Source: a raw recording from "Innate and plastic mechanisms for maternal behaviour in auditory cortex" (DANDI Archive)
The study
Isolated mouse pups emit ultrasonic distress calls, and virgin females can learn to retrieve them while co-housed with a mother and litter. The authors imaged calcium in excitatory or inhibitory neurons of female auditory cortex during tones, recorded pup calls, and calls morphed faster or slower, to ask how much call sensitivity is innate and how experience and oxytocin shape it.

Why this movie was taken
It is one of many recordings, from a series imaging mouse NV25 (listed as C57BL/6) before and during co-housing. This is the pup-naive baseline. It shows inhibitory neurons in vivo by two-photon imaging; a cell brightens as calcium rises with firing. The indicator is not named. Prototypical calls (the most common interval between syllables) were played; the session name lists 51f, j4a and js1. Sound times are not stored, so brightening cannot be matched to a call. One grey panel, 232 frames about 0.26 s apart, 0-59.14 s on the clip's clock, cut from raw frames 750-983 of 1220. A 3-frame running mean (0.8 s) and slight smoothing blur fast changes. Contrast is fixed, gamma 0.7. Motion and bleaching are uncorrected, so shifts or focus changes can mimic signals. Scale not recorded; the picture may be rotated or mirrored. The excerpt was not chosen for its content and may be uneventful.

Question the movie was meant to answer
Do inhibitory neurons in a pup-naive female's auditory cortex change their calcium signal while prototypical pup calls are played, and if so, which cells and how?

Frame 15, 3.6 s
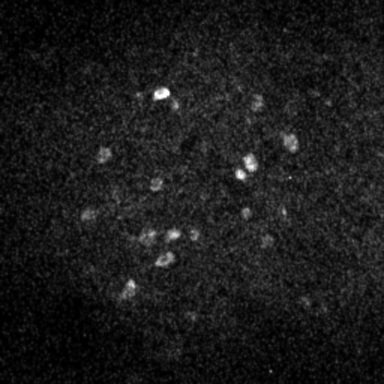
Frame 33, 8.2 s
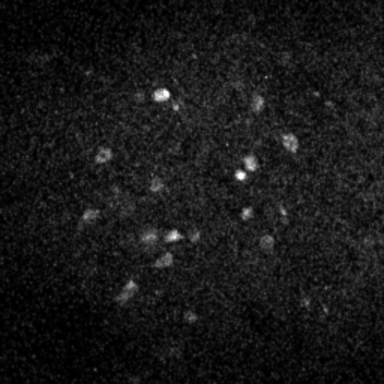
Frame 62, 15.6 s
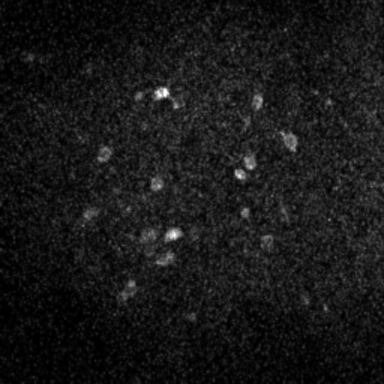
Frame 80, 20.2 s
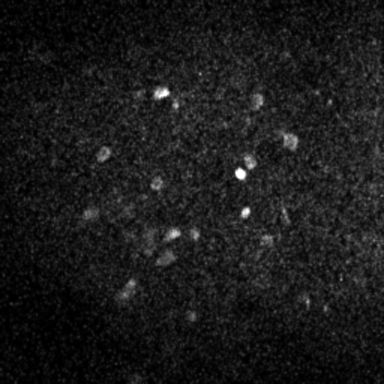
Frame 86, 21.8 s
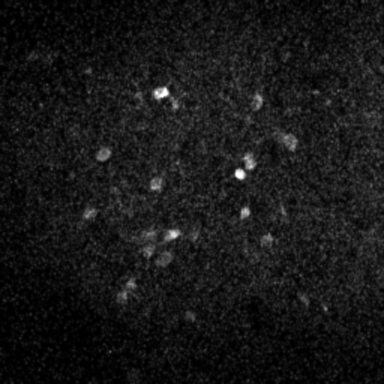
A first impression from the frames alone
Three separated small interneurons repeatedly rise together while most other somata stay nearly flat. Frames: these somata brighten together near 5.5, 16-20, 23-26, 45-46 and 54-55 s. The middle cluster cell and the larger touching partner do not follow reliably; both are nearly flat at 45 and 54 s. My notes give a detrended correlation of about 0.8 for the trio. Knowledge: interneurons of one subtype often share arousal or local drive and can be electrically coupled. Inference: the trio may be a functional or subtype-specific ensemble present before pup experience. Small cells also leave the focal plane easily, so shared depth motion is the main rival. A later recording of apparently the same field reportedly lacked this joint response, so the coupling may depend on state or depth.

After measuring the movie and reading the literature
Three small inhibitory neurons brighten together repeatedly
In one minute of recording from the auditory cortex of one mouse that had never met pups, three small, separated inhibitory cells brightened together in all five episodes seen, more in step than any other three cells measured there, but the cause is unknown and a later recording of apparently the same cells showed only small, weakly linked changes.

What drives these cells is untested: the file has no sound times, running, pupil or stain, and no depth-matched repeat exists among the movies opened.

The co-activity itself is real. In the auditory cortex of one pup-naive female, three small inhibitory cells brightened together in 5 of 5 episodes; no other of 24 measured structures did so in more than three. They correlate at 0.77-0.82, against a median of 0.05 between the others, and are the tightest of 2,925 triples. None of 2,000 sets of shifted traces held so tight a triple (maximum 0.73). No single episode carries it, and weaker coupling remains between episodes (0.46-0.66).

Neither the three-frame averaging nor the contrast made it: every third frame gives 0.76-0.83, and gamma was inverted, though clipping flattens cell A. The clip is one minute cut from about five, so how common it is cannot be known; a single-plane recording also permits depth shifts.

Depth motion is unlikely, not excluded. The cells brighten 1.8- to 4.2-fold without moving, and regressing motion, sharpness, global signal and a dendrite leaves 0.71-0.78. Against this, one landmark cell dims 22% and that dendrite brightens 32-70% in three episodes; a focus index correlates -0.53 with the trio. The separation from other cells is graded: five others follow partly (0.54-0.62), and removing broad image components makes one trio pair ordinary (0.38-0.44). Without detrending, another pair is tighter (0.81).

Diffuse background fluorescence also rises, about half a second earlier at best match, but removing it leaves 0.67-0.78. I infer shared drive from brain state, with sound as a serious alternative. One subtype is a guess, and size does not predict membership.

In a recording 24 h before first retrieval, apparently the same cells correlate weakly (0.27, 0.29, -0.04), the first two above chance (0.18). Of four background surges there, one exceeds the largest in the naive clip (0.37 against 0.28); the three others are smaller (0.17-0.20). At that surge A and B rise within 2 s but little (166 and 91 raw units, against maxima of 858 and 1,189 in the naive clip). Naive-clip coupling at a fifth of its strength would have been seen. Depth, state, calls and experience are confounded, so this says nothing about pup experience.

Nearest opened work describes subtype-linked synchrony in visual cortex (PMC6557841). What remains new is one unidentified example. The source paper itself could not be read.

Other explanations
Response to the played calls, about 30%: sounds were playing and background leads; irregular timing is weak evidence against, since the playback schedule is unknown. Electrical or synaptic coupling: compatible with both; untestable at 0.26 s frames averaged over three. Depth motion, about 8%: for it, TR falls 22%, the dendrite brightens 32-70% in three episodes, and a focus-related index correlates -0.53 with the trio; the index and dendrite may also carry real activity. Against it, fixed centroids, 1.8-4.2-fold peaks, three steady landmarks, regressors leaving at least 0.71, and coupling in both halves of the focus index (0.65-0.83). Background contamination, about 2%: the coupling is 0.76-0.82 at subtraction factors 0, 0.7 and 1.0. Chance among triples: none of 2,000 shifts. The weaker later coupling could be depth (A 412 vs 1040, B 365 vs 489, C 344 vs 317), state, calls or experience; these are confounded.

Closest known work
Nearest opened: PMC6557841 (passages): in V1, PV and VIP interneurons synchronise within type and SST cells split into coupled and uncoupled groups. Same: a coupled subset of interneurons. Differs: V1, identified types, many animals. Also opened in passages: PMC9279161, V1 inhibitory subtypes correlate and follow brain state; PMC9683790, VIP cells, also in auditory cortex, recruited together by reinforcement and arousal. Not opened, search abstracts only: PMC6751373, PMC8058405 (VIP and movement in auditory cortex), PMC6968873 (stability of auditory cortex correlations). Left as new: only one further example, in unidentified interneurons of one pup-naive female.

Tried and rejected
Processing as the cause: sampling every third frame, which removes overlap from the 3-frame mean, leaves 0.76-0.83; shifted controls keep each trace's smoothness. Chance from preselection: rejected. Small size predicts membership: not supported (10 other cells, rho 0.47, p 0.17, larger cells if anything). Image motion as running: no relation beyond chance. My own first claims withdrawn: landmarks 'no more than 13%' omitted TR and the dendrite; the later trio is not 'silent' or 'uncoupled'; large surges there are 1 of 4, not general. In rec_15980765 and rec_15980995 no triple was as tight (0.43, 0.48).

